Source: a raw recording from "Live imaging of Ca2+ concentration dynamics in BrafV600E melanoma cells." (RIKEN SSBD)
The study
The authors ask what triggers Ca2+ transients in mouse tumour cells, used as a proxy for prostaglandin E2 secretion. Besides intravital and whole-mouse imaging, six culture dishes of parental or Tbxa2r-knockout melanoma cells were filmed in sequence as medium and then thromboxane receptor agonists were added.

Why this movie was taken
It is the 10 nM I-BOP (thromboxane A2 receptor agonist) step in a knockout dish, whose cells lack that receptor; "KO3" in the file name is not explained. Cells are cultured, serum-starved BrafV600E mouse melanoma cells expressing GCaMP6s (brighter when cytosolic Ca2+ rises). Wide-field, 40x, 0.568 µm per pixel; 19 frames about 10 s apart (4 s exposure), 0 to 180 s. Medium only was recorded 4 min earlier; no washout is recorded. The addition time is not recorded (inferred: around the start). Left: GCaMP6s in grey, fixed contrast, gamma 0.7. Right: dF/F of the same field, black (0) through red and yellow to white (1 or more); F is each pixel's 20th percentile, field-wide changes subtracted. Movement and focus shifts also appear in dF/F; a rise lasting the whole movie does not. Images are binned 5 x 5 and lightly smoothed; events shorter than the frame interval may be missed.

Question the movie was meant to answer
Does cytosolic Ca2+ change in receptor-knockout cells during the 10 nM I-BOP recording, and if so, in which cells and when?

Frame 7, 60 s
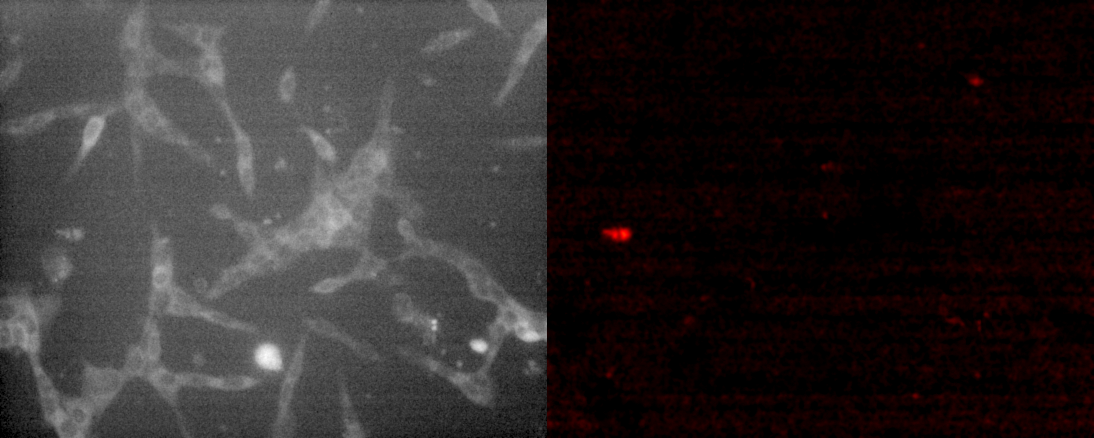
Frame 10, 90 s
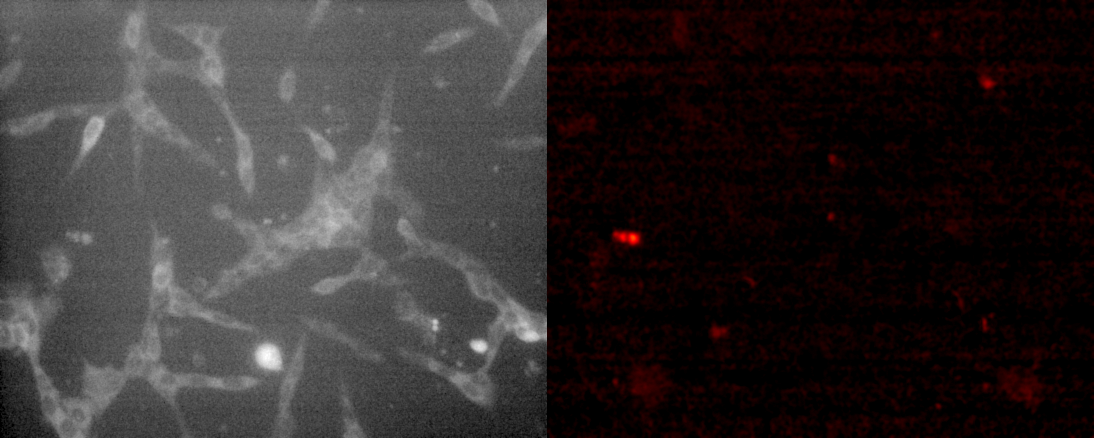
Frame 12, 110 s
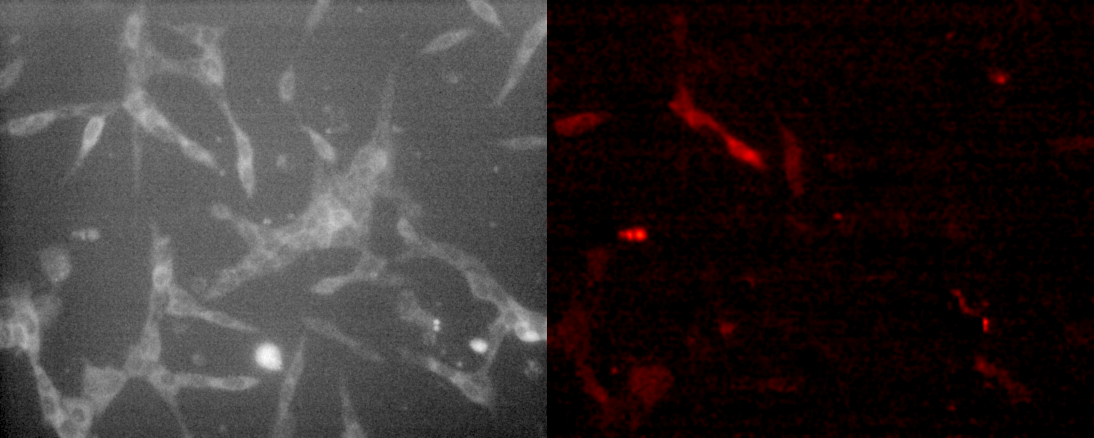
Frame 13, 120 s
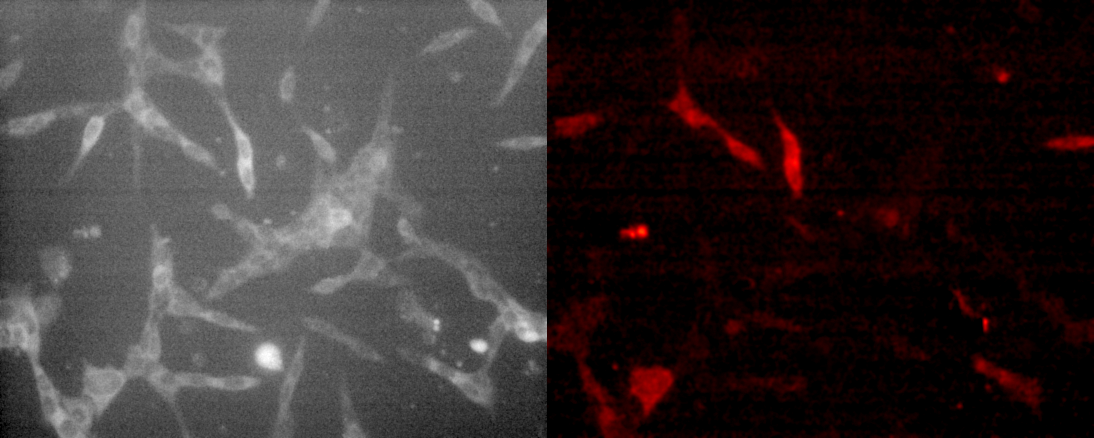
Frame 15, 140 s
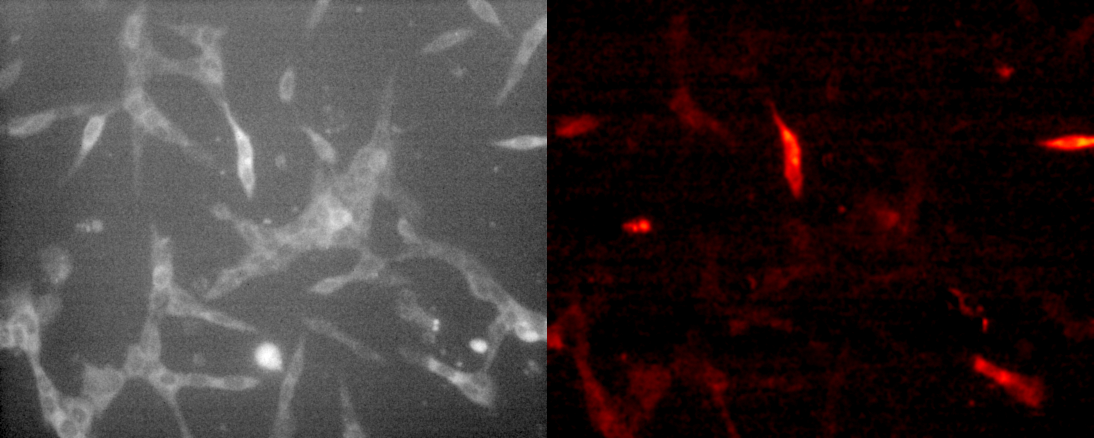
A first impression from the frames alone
Separate drifting bodies turn onto a new course just as Ca2+ rises begin. Seen: all three bodies first drift toward the right and bottom, then turn to the right and top at about 90-110 s, while attached cells hold position. The lumpy body also reverses its rotation: its long axis levels out until about 80-90 s, then tilts back the other way. Inference: a coordinated turn with reversed rotation suggests that flow or shear in the medium changed, not the stage. Known: many cells raise Ca2+ in response to shear, often through mechanosensitive channels or ATP release. Flow is therefore a receptor-independent candidate trigger, although coincidence is possible.

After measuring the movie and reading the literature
Drifting debris curves around as calcium flashes begin
Loose debris above receptor-lacking melanoma cells changed direction within about 30 seconds of a burst of calcium rises in one film, but no other film opened repeated the pairing and nothing tested shows that the moving fluid caused the rises.

The test that would decide the claim cannot be run: the film has no addition time, no matched medium-only control for this dish here and no channel or ATP block. What follows is a coincidence in one film.

The motion is partly as described. Attached cells stay within 0.12 pixel, so the stage did not move. Two of the three named bodies clearly reverse from downward to upward drift: lumpy from 0.19 down to 0.21 um/s up, upper from 0.11 down to 0.14 up. The dim body's upward drift is only 0.02 +/- 0.01. Of four further specks, three are compatible and one already rises before the turn. The lumpy body's axis swings from +43 to -11 and back to +17 degrees. The reversal lies near 80-90 s; one path is a smooth curve, the other a sharper bend. Binning and exposure blur cannot produce a reversal.

Ca2+ rises follow: eight of ten chosen cells reach half-maximum at 98-122 s. The clustering is unlikely by chance if cells are independent (8 of 13 events within 20 s, p 0.0075), and was not seen in four other movies tested. Connected cells are not independent, so I do not lean on that value. Whole-field sharpness changes too, although three clean dots stay stable.

Does flow cause the rises? Against: the lumpy body was fastest in the first 30 s, without a cluster. Eight minutes later, all three bodies followed through the same dish drift steadily down, and another reaches about 0.5 um/s, with only a few scattered rises. That film has no turn, so it tests speed, not turning. Assuming debris 5 um above the cells, shear is about 0.001 dyn/cm2, well below published 1-10 or slightly under 0.1. For: speed rose towards onset in two of three continuous tracks, so I no longer say flow was unremarkable then.

I also tested whether a signal crossed the field. Eight hand-picked cells fire left to right (rho 0.81), but the larger event list shows no order (rho -0.03). I count this as failed.

No other movie of five pairs a turn with clustered firing. The best guess, untested, is that drift and rises are separate late consequences of one disturbance. Release of ATP by mild disturbance is already reviewed, and a related study excludes flowing debris as a nuisance. The source paper was not found. Nothing beyond an unrepeated coincidence is new.

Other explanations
1. Flow or shear directly triggers the rises (about 8%): for, timing within about 30 s and speed rise in two of three continuous tracks; against, points in best explanation. 2. Late solute or ATP carried or spreading in the medium (about 20%): for, eight hand-picked cells ordered left to right (rho 0.81, p 0.015), found after the fact; against, the order vanishes in the 13 automated, hand-filtered events (rho -0.03, p 0.92), and the apparent 17 um/s far exceeds debris speed. 3. Chance clustering of spontaneous rises (about 20%, lowered after the cluster test): scattered rises occur in other dishes, untreated parental cells included, but connected neighbours are not independent, which weakens p. 4. Focus change makes rises look synchronous (about 5%): for, whole-field sharpness up to 13% higher at 120-140 s, a body blurs at frame 10, and 4 of 7 dots change in width or brightness or overlap neighbours; against, three clean dots are stable and cells rise and fall separately. 5. Stage movement: excluded. The remainder is other causes.

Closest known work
Nearest: PMC5610203 (opened, passages), a review: gentle mechanical disturbance of cultures, medium changes and flow included, releases ATP that acts on purinergic receptors. Same: receptor-independent trigger idea. Differs: no melanoma or debris tracking. PMC4385995 (opened, passages): 1-10 dyn/cm2 shear steps raise Ca2+ in lymphatic endothelium; about 1000-fold above the estimate here. PMC11167526 (opened, passages): astrocyte set point below about 0.1 dyn/cm2 with albumin; other cell type, about 100-fold above the estimate. PMC10945702 (opened, passages): Ca2+ and PGE2; debris treated as nuisance. PMC9458129 (abstract opening only): shear and Piezo1 in colorectal cancer cells. Left as new: only an unrepeated coincidence in one film.

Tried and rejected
Stage drift. All three bodies turning upward: narrowed to two. Flow common to every speck: one goes against. Left-to-right Ca2+ order: not reproduced. My claim that speed was not unusual at onset: dropped, since mean and two of three continuous tracks rise from 30-60 s to 90-120 s. A check tracks of the dim body and two specks jumped to other objects and were replaced by a check. The other KO dish's track at (400,289) mixes debris with a flashing cell. A check counts contain edge noise and debris; a check used a hand-filtered list, one time in the 500 nM list being entered as 85 rather than 100 s, which does not change its conclusion of few scattered events. Processing: 5 x 5 binning, smoothing and 4 s exposure blur a 0.5 um/s body by about 2 um (3.5 px) but cannot make it reverse; tracks use the grey panel, not dF/F; gamma was undone for Ca2+. The 10 s sampling makes onset order across 98-122 s only about two frames deep.

